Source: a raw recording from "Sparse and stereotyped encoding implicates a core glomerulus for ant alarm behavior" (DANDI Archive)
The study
The authors image odour-evoked calcium responses in the antennal lobe, the brain's first smell centre, of living clonal raider ants (Ooceraea biroi). They ask how alarm pheromones are represented across its glomeruli and how alike this is between individuals.

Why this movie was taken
It is one of many recordings, each with one odour (alarm pheromone, general odorant or control). This is a negative control, paraffin oil alone, given from 2.3 to 7.3 s, in an ant of the general odorant experiment. The ant is a 60-day-old transgenic worker (ObirOrco-QF2, 15xQUAS-GCaMP6s, ie1-DsRed). GCaMP6s in olfactory sensory neuron axons brightens as calcium rises. Two-photon imaging of the right antennal lobe; up is lateral, right anterior, though the picture may be rotated or mirrored. Left: fluorescence, dim planes brightened. Right: rise over the first two volumes, black 0% or less to white +300%; falls are not shown, and movement or depth drift can cause speckle, patches or bright edges. Maximum projection of 8 of 33 planes (35-140 µm deep), so depth is lost. Sideways shifts were corrected per plane; bleaching was not. 40 volumes, about 1.2 s apart, 0 to 47.18 s; 0.385 µm per pixel.

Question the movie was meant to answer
Does fluorescence in the antennal lobe change during or after paraffin oil alone, and if so where and when?

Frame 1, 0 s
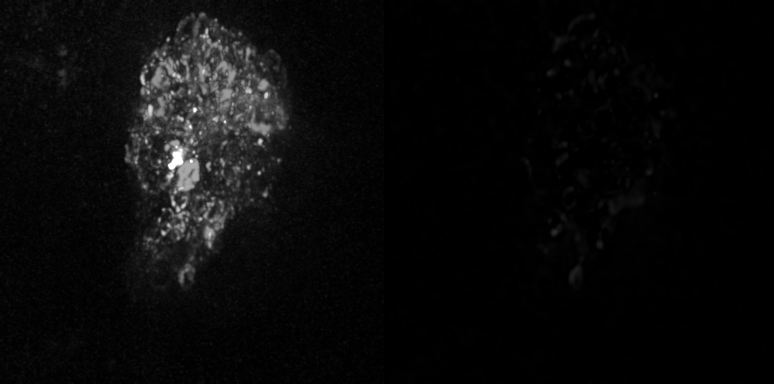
The olfactory sensory neurons are at rest, before any stimulus. Their cell bodies sit in the antenna, and their axons run up the antennal nerve into this lobe. There they branch and end in glomeruli, small balls of neuropil where they contact projection neurons and local interneurons. In insects generally, axons carrying the same odorant receptor converge on the same glomerulus, so an odour becomes a spatial pattern of active glomeruli. Clonal raider ants have about 500. Because Orco is the co-receptor that odorant receptors need, this driver labels most of these axons but not their partner neurons.

When spikes reach the terminals, calcium enters and GCaMP6s brightens. Paraffin oil, the odour solvent, will test whether the vehicle or its delivery does this alone.

Resting GCaMP6s fluorescence already outlines a densely innervated lobe of packed patches and puncta that narrows at one end. A compact cluster is much brighter, which could mean more indicator, denser axons or higher resting calcium; one image cannot separate these. The change map is nearly empty, but this volume is part of its own baseline, so that is expected. The faint rims and spots probably reflect slight movement, or small spontaneous fluctuations, between the two baseline volumes.

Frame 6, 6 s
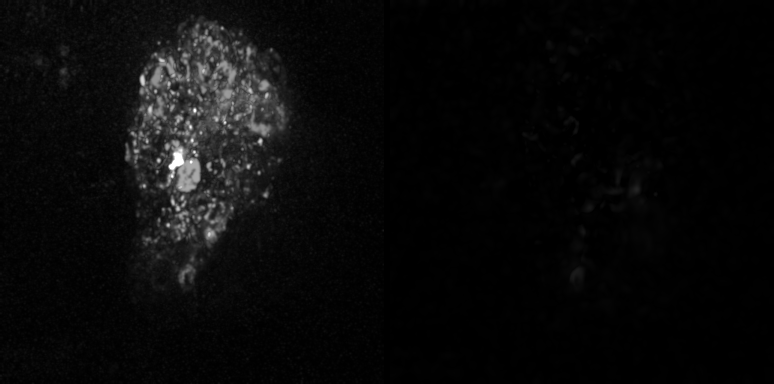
The lobe most likely moved in depth just as paraffin oil delivery began, then settled back; the frames do not show a clear olfactory response. From about 2 to 4 s, apparent rises spread across nearly the whole lobe, strongest toward its narrow end. The anatomy changed with them: the large rounded patch beside the brightest cluster gave way to a smaller, irregular profile, hollow-looking outlines appeared, and new structures showed beyond the broad end. Calcium entry would brighten terminals in place rather than swap one set of profiles for another.

By 6 s the original anatomy had returned and the map was almost empty, although the oil was still on, so no strong sustained calcium rise is visible. Muscle contraction or haemolymph pressure probably shifted the brain. The ant may have reacted to the delivery, but one coincidence cannot show that, and a small, brief response during the shift could be hidden.

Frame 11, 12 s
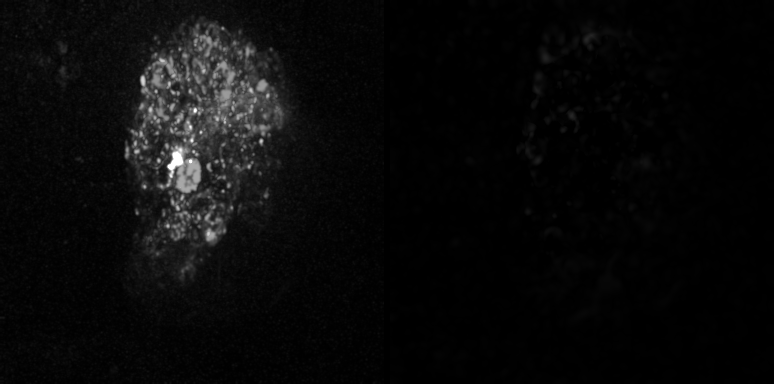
The lobe most likely shifted in depth a second time, as paraffin oil delivery ended, and again returned. From about 7 to 10 s the rounded patch beside the brightest cluster shrank to an irregular profile, hollow outlines reappeared, and a thin curved strand, probably an axon bundle lying at another depth, crossed the broad half. Scattered rises accompanied these swaps, then nearly all vanished together by 11 s as the rounded patch came back. A calcium response should instead brighten terminals in place and fade with GCaMP6s's slower decay, though a small off-response could be hidden.

Shifts near both onset and offset make a link to delivery more plausible, perhaps a twitch of the ant or a brief jolt in airflow, sensed by the antennae, as the valves switch. In this group's set-up, described for a sister study, air is redirected rather than added (PMC11265976), so a lasting change in flow is less likely. Spontaneous movement remains possible.

By 12 s the map holds only faint rims. The narrow end looks dimmer than at 0 s, but it matches the second baseline volume, so the lobe is fully back at rest; at 0 s it probably lay slightly toward the displaced position. No sustained olfactory activation is visible after the oil.

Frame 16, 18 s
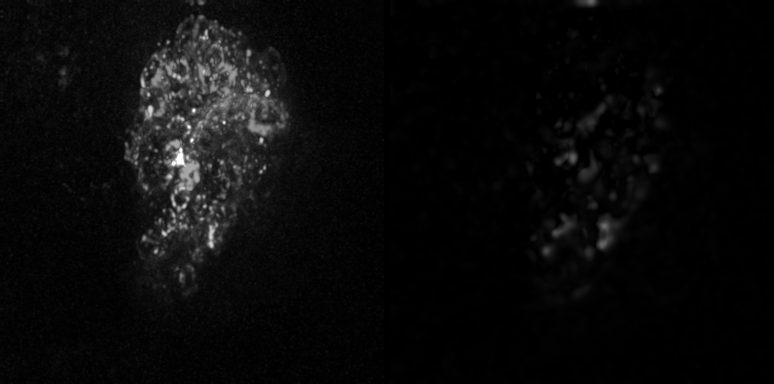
The lobe kept shifting in depth long after paraffin oil delivery ended, which points to the ant's own movement rather than smell. At 13 s the rounded patch beside the brightest cluster collapsed to a smaller profile, the curved strand and hollow outlines reappeared, and structures came into view beyond the broad end. This eased at 15 s, the resting anatomy was back at 16 to 17 s with the map nearly empty, and a somewhat weaker shift followed at 18 s.

The same spots, including two near the narrow end, light up in both shifts, as expected if the brain moves repeatedly along one path and exposes the same neuropil. Episodes about 5 s apart suggest a recurring pull, perhaps from gut or head muscles or haemolymph pumping, though sampling every 1.2 s could disguise a faster rhythm.

The shifts therefore do not need delivery, and its onset and offset may have coincided with two of them. A trigger is not ruled out: in two other control ants of this study, apparent rises also burst across the lobe in the first volume of paraffin oil, probably through movement. At 16 to 17 s no late olfactory activation is visible.

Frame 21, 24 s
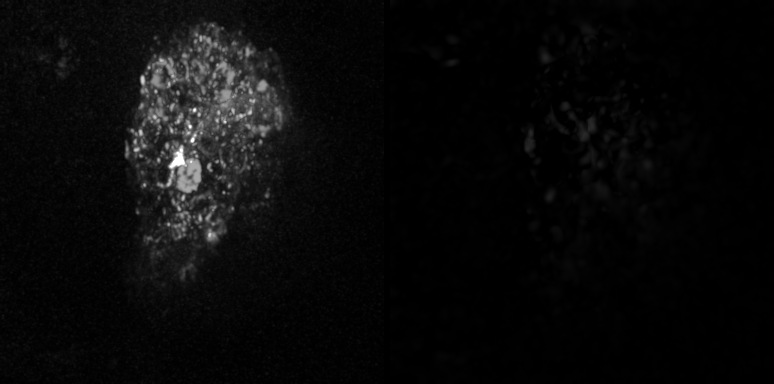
The lobe stayed in its displaced position for about 4 s, then returned between 22 and 23 s. Through 18 to 22 s the patch beside the brightest cluster remained small and irregular, with the curved strand and hollow outlines in view. The rounded patch then came back and nearly all the apparent rises vanished within one volume. Such a hold fits a sustained muscle contraction or pressure change better than a brief twitch, so the movement varies in duration even though episodes begin roughly 5 s apart.

The hollow outlines are probably glomeruli in section: in honeybees, sensory axons end mainly in the outer rim. One at the narrow tip, faint at 18 to 19 s, brightened at 21 to 22 s. Its sensory terminals may have fired spontaneously, but a slightly deeper shift could do the same, and the return hid any decay.

By 24 s only weak, scattered rises remain, so these axons show no clear late response to paraffin oil.

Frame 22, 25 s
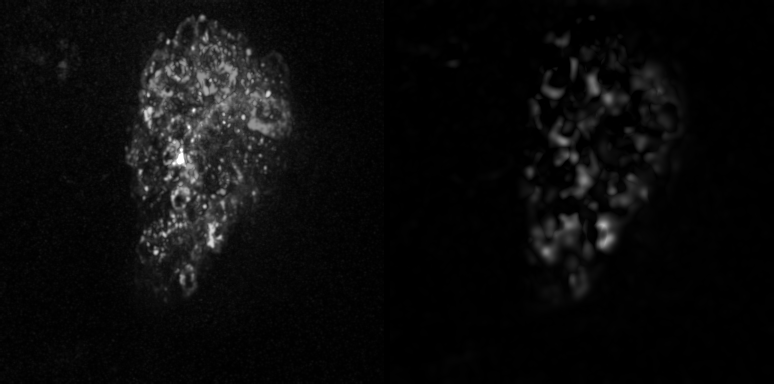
The lobe moved in depth again, about 18 s after the paraffin oil ended, so this fifth episode fits the ant's own movement better than a delayed smell response. Within one volume, the rounded patch beside the brightest cluster gave way to a small hollow profile, and ring-shaped outlines, probably glomerular rims, appeared along the flanks and at the tip. The apparent rises form crescents and patches across the lobe, with the familiar pair near the narrow end again strongest. Calcium entry could brighten those terminals, but would not remove the neighbouring patch.

The tip glomerulus reappeared along with the shift, which weakens the earlier idea that its axons fired spontaneously and favours displacement.

After the long hold, this shift began about 7 s after the previous one, so the rhythm is looser than 5 s. The lobe rested only about 2 s, as between earlier episodes; perhaps a muscle or pump contracts for varying times, then relaxes briefly.

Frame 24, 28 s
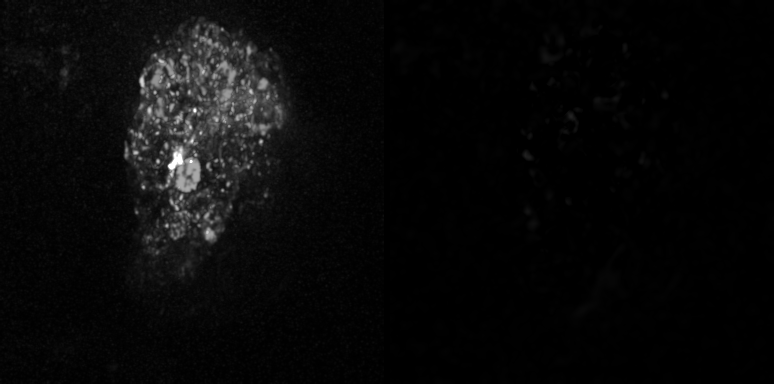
The lobe stayed displaced for about two volumes, then returned to rest between 27 and 28 s, ending the fifth episode without a clear olfactory response. At 27 s the hollow outlines and curved strand were still in view. The apparent rises had weakened unevenly, most in the broad half, while a bright structure appeared well beyond the broad end. That structure also came into view during the milder shifts at 4, 13 and 19 s, and the anatomy at 27 s lies slightly nearer rest than at 25 s. The brain had therefore probably begun to ease back, rather than slide further.

By 28 s the rounded patch beside the brightest cluster had its familiar divided shape again, and nearly every apparent rise had gone together, including the pair near the narrow end. Sensory terminals would usually fade more gradually as calcium was cleared and GCaMP6s released it, so this supports a mechanical return, probably a muscle relaxing or pressure falling.

Only faint rims remain, mostly along one flank. About 21 s after the oil ended, the axons show no lasting calcium rise, though a small one during the shift could be hidden.

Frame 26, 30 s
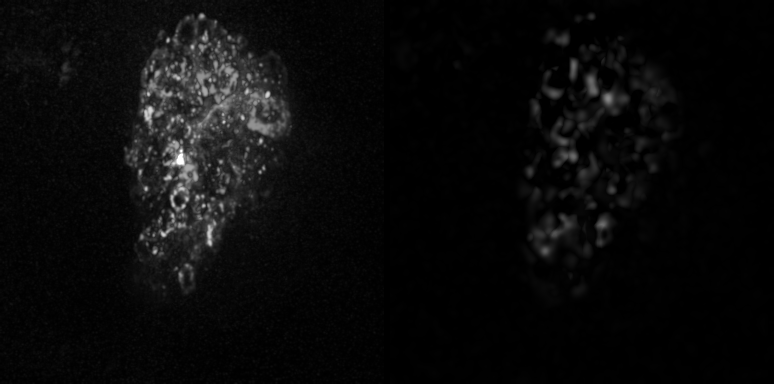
The lobe began a sixth depth shift about 22 s after the paraffin oil ended, more gradually than the fifth. At 29 s the rounded patch beside the brightest cluster had shrunk but not gone, while a ring-shaped outline already lay next to it and the curved strand was back. By 30 s the patch was nearly lost and the apparent rises had grown into crescents across the lobe. The lobe may have paused partway, or moved while its planes were being scanned in turn.

The tip glomerulus was clearest at 29 s and slightly fainter at 30 s, as the shift deepened. Its rim probably lies at an intermediate depth and was carried into, then partly past, the imaged planes, although a brief spontaneous calcium rise is possible.

This shift began only about 3.6 s after the start of the last, following a rest of a single volume. The recurring pull, probably muscular or haemolymph-driven, therefore continues without the stimulus, and no separate olfactory response is evident.

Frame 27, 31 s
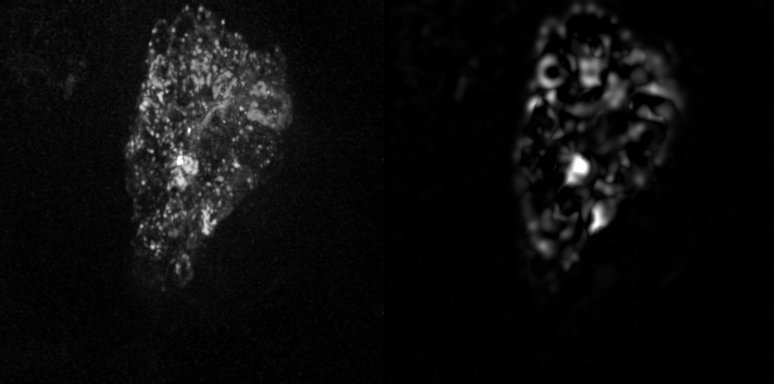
The lobe most likely moved along a different path, or well past its earlier displaced position, rather than returning to rest as earlier episodes did. The small ring beside the brightest cluster gave way within one volume to a broad, lumpy patch, while the tip glomerulus and the broad end both shifted slightly toward the broad end. Rises now trace the lobe's edges, a ring-shaped glomerulus on the broad half's flank and the curved strand, as expected when structures slide over previously darker places.

Two compact rises stand out as the strongest yet, at the patch and along the flank near the narrow end. The second lies within about 2.5 µm of one of the familiar pair that lit up in every earlier shift, which fits neuropil that comes into view whenever the lobe moves. Sensory terminals at both sites could have fired spontaneously, and calcium could add to the shift. However, both rises appeared together with the anatomical change, so dense axon terminals moving into view explain them more simply. A rise that stayed and slowly decayed in restored anatomy would favour calcium. About 24 s after paraffin oil ended, a delayed odour response seems unlikely.

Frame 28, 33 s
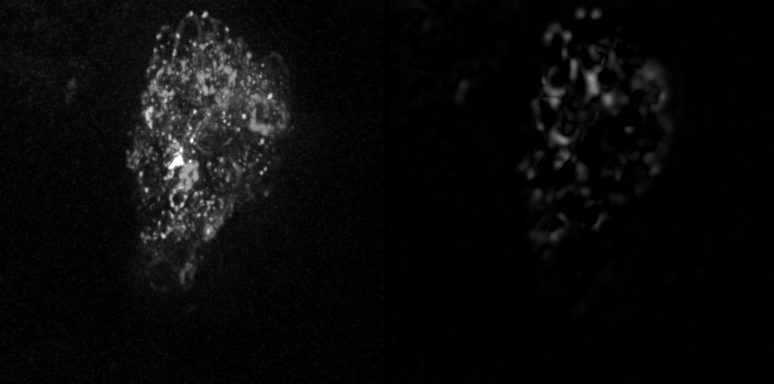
The lobe most likely slid back from its 31 s position to about where it lay when displaced at 25 to 30 s, not to rest. Within one volume the broad, lumpy patch gave way to the compact brightest cluster, with a smaller irregular patch and a ring just beyond it, as during those earlier shifts, and the curved strand faded. Hollow outlines, probably glomerular rims, remain at the broad end and narrow tip. The 31 s excursion therefore probably went past the earlier displaced position, and that position now serves as the turning point.

The two strongest rises, at the patch and along the flank near the narrow end, vanished together with that change, leaving less than a tenth of each in place after 1.2 s. GCaMP6s in solution at 20 °C loses half its signal in about 0.8 s (PMC5138832), so about a third should have remained. The abrupt loss supports displacement over spontaneous firing. It does not exclude firing, because those terminals may simply have left the imaged planes.

The weak crescents and paired spots at the broad edge fit the remaining displacement. About 25 s after the oil, no olfactory response is evident.

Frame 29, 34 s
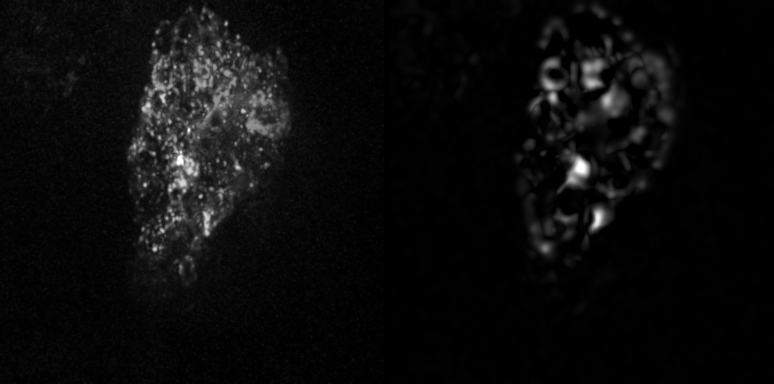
The lobe most likely swung back to the displaced position it held at 31 s, within one volume and about 27 s after the paraffin oil ended. The broad, lumpy patch returned, while the brightest cluster beside it shrank and dimmed, the curved strand reappeared in the broad half, and the hollow outline at the narrow tip became smaller. Those swaps indicate that the imaged planes again cut different neuropil.

The same two strong rises, at the patch and along the flank near the narrow end, came back with this anatomy. Having appeared, vanished and returned in step with it, they are better explained by dense axon terminals moving in and out of the planes than by repeated spontaneous firing, although firing could still add to them. The flank glomerulus now shows a nearly complete ring, probably its terminal-rich rim moving into view.

The 31 s position is therefore one the brain can revisit, perhaps a stronger version of the same muscular or haemolymph-driven pull. No separate olfactory response is evident.

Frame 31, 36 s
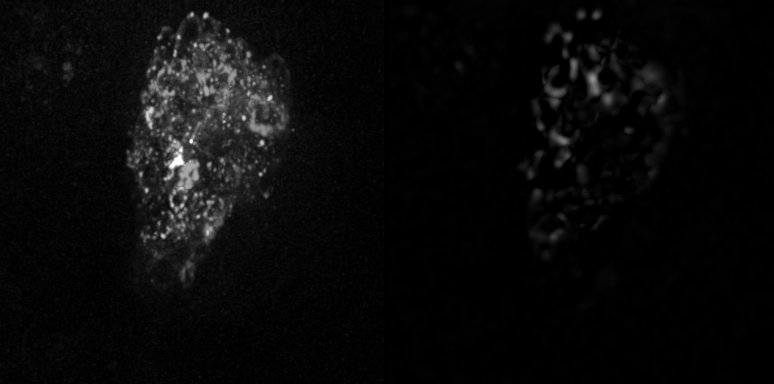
The lobe moved slightly further along its large excursion at 35 s, then slid back by 36 s to the same partly displaced position it held at 33 s, about 29 s after the paraffin oil ended. At 35 s the rise at the lumpy patch broadened, and new crescents spread along the broad half's flank as the curved strand and flank glomerulus came more fully into view. Within one volume the brightest cluster then regained its size, with a lobed patch and a ring beside it, and both strong rises vanished.

Only about a twentieth of each rise was left in place after 1.2 s, whereas GCaMP6s decay alone should leave a clear trace. This again favours displacement over firing, although any active terminals could have left the imaged planes.

Weak crescents in the broad half and hollow outlines at both ends fit a lobe that has not returned to rest. The large excursion lasted about two volumes, so the pull, probably muscular or haemolymph-driven, was briefly sustained. No separate olfactory response is evident.

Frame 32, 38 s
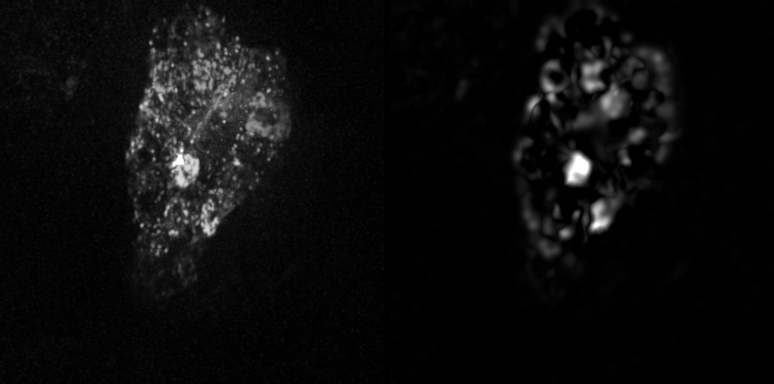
The lobe most likely swung back into its large excursion within one volume, a third visit to this position and about 30 s after the paraffin oil ended. The broad, lumpy patch replaced the compact cluster and lobed patch, the curved strand sharpened in the broad half, and the pale hollow outlines around the broad end faded. Both strong rises, at the patch and along the flank near the narrow end, returned with these swaps, and the flank glomerulus changed from a crescent to a ring as its rim entered the planes.

Visits at 31, 34 to 35 and 38 s, separated by single-volume partial returns, suggest that the pull, probably muscular or haemolymph-driven, now recurs about every 2.4 to 3.6 s, two or three volumes, and relaxes only as far as the earlier displaced position.

A softer, rounded rise beside the strand was already faint at 36 s and is now brighter. Spontaneous calcium entry could contribute there, but neuropil moving into view is simpler. No separate olfactory response is evident.

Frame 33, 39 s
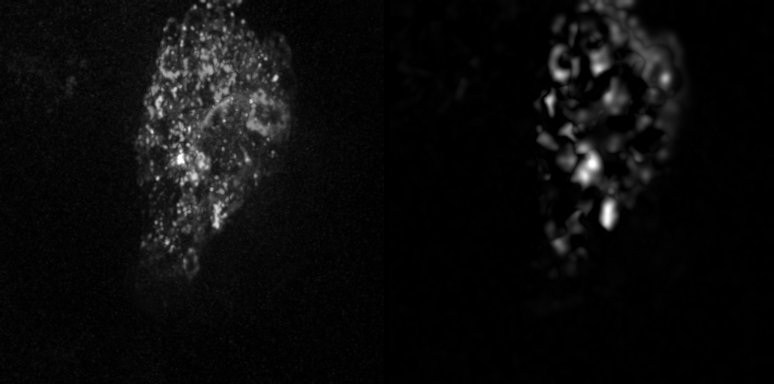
The lobe most likely moved beyond the position it held at 38 s rather than sliding back toward rest, about 31 s after the paraffin oil ended. The broad, lumpy patch broke into a smaller, grainier profile within one volume, while the curved strand became a clearer arc leading toward a hollow glomerulus on the broad half's opposite flank. The tip glomerulus now shows a small, distinct ring. The flank glomerulus moved about 6 µm toward the broad end, bringing diffuse rises to that edge, whereas the two strong rises moved about 4 µm, mostly sideways.

The two strongest rises changed shape with this anatomy: the one at the patch weakened and split, and the one near the narrow end narrowed. The softer rise beside the strand also shrank. Sensory terminals could still be firing, but neuropil passing through the planes explains these coordinated changes better.

A second volume in the excursion matches the visit at 34 to 35 s, so the pull, probably muscular or haemolymph-driven, is keeping to its recent pattern. No separate olfactory response is evident.

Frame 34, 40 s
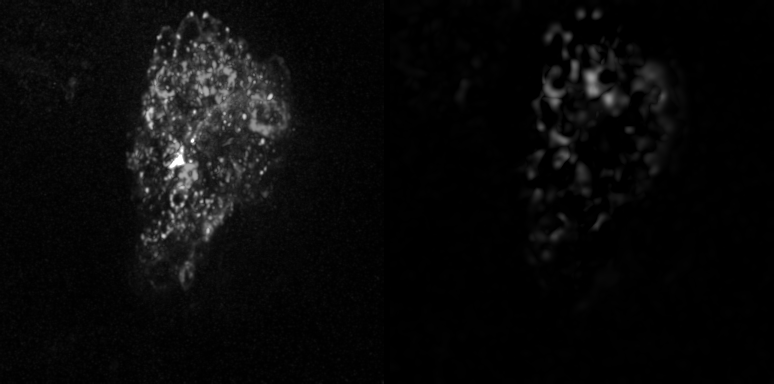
The lobe most likely slid back from its large excursion within one volume, about 33 s after the paraffin oil ended, and again stopped near the earlier displaced position rather than at rest. The brightest cluster regained its compact form with a small ring beside it, and hollow outlines, probably glomerular rims, reappeared at the broad end. The hollow glomerulus on the opposite flank and part of the curved strand remain in view, so the planes still cut the neuropil at an intermediate depth.

Both strong rises, at the patch and near the narrow end, vanished with this change, a third loss in step with the anatomy. Weaker rises persist in the broad half, including the flank glomerulus's arc and the spot beside the strand. Lingering calcium could contribute there, but incomplete return is simpler.

The excursion again lasted about two volumes, as at 34 to 35 s, so the pull, probably muscular or haemolymph-driven, still recurs every two or three volumes. No separate olfactory response is evident.

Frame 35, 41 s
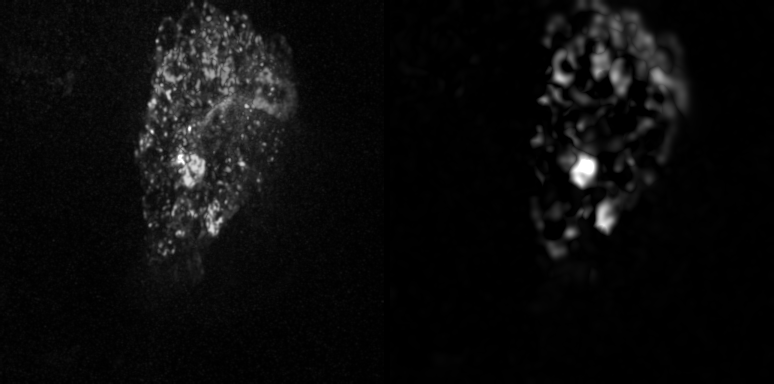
The lobe most likely swung into its large excursion for a fourth time, within one volume and about 34 s after the paraffin oil ended. The broad, lumpy patch replaced the brightest cluster and its small ring, the curved strand now runs into a band where the hollow glomerulus lay on the opposite flank, and the tip glomerulus nearly faded out.

Both strong rises, at the patch and near the narrow end, returned with this anatomy. The flank glomerulus's arc and the spots beside the strand moved about 8 µm toward the broad end together, while the narrow end shifted only 2 to 3 µm, mostly sideways. The lobe may tilt or stretch as it moves, although each plane was aligned separately, which could also offset structures lying at different depths. Lingering calcium could not explain that movement, though it could still add brightness.

Visits beginning at 31, 34, 38 and 41 s support a pull, probably muscular or haemolymph-driven, recurring every 2.4 to 3.6 s. No separate olfactory response is evident.

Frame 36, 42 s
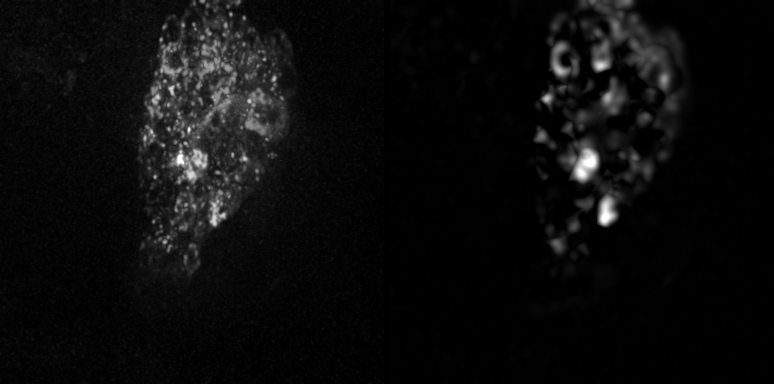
The lobe most likely moved further along its large excursion within one volume, about 35 s after the paraffin oil ended, repeating the step seen from 38 to 39 s. The broad, lumpy patch again became a smaller, grainier profile, the curved strand again led to a hollow glomerulus on the opposite flank, and the tip glomerulus regained its ring. The flank glomerulus's arc closed into a nearly complete ring as more of its rim entered the planes, and both halves of the lobe shifted together by about 2 µm toward the broad end.

Both strong rises stayed. The one at the patch elongated into two lobes, and the one near the narrow end kept its width but brightened. Added calcium could explain the brightening, but these changes came with the anatomy, so displacement is simpler.

Passing through similar views in the same order suggests that one recurring pull, probably muscular or haemolymph-driven, carries the brain along a fairly repeatable path. No separate olfactory response is evident.

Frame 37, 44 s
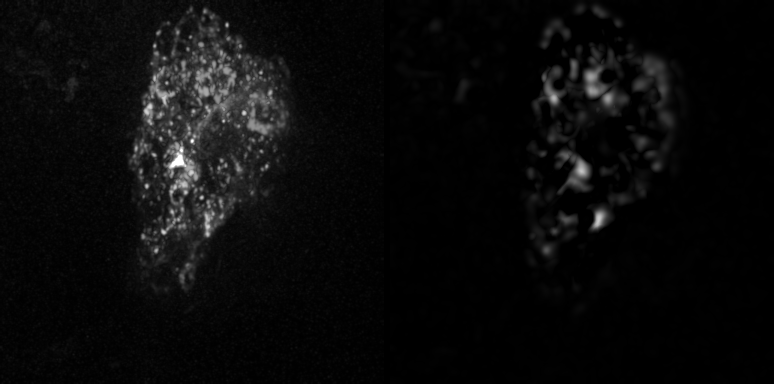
The lobe most likely slid partway back from its large excursion within one volume, about 36 s after the paraffin oil ended, stopping further from rest than at 33, 36 or 40 s. The brightest cluster regained its compact form with a small ring beside it, and the whole outline moved toward the narrow end. The curved strand and the hollow glomerulus on the opposite flank remain in view, as expected at an intermediate depth.

Unlike earlier returns, both strong rises weakened without vanishing. A partial fade over 1.2 s could be GCaMP6s decaying after sensory terminals fired. However, the rise near the narrow end thinned to a crescent, the one at the patch became a wedge with a streak, and the flank glomerulus's ring opened into an arc, all displaced with the tissue. Decay alone would dim them in place, so incomplete return is simpler.

The excursion again lasted about two volumes, so the pull, probably muscular or haemolymph-driven, kept its pace but relaxed less. No separate olfactory response is evident.

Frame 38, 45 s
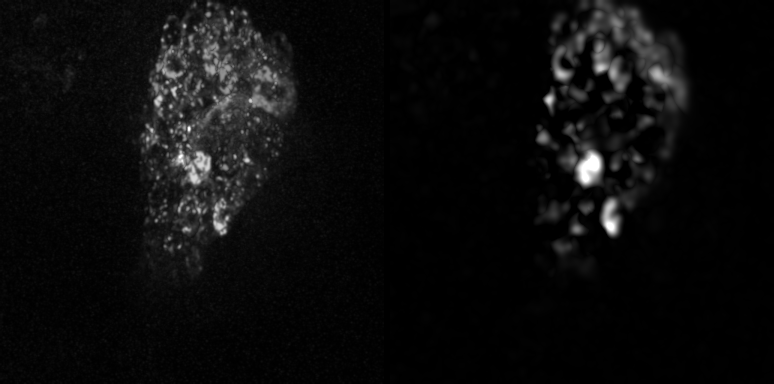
The lobe most likely swung into its large excursion for a fifth time, within one volume and about 38 s after the paraffin oil ended. The broad, lumpy patch replaced the compact brightest cluster, the tip glomerulus almost faded out, and the outline moved toward the broad end. After an incomplete relaxation the pull, probably muscular or haemolymph-driven, still came back 3.6 s after its last visit began.

The two strongest rises grew again instead of continuing to fade, which weakens GCaMP6s decay as the reason they dimmed at 44 s. The one near the narrow end now matches a bright C-shaped profile in the fluorescence, probably a glomerular rim rich in sensory terminals. Firing there could still add brightness.

The broad half, including the flank glomerulus's arc, moved about 9 µm toward the broad end, whereas the two strong rises moved about 4 µm, mostly sideways. As at 41 s, the lobe may tilt or stretch, or the separately aligned planes may have slipped relative to each other. No separate olfactory response is evident.

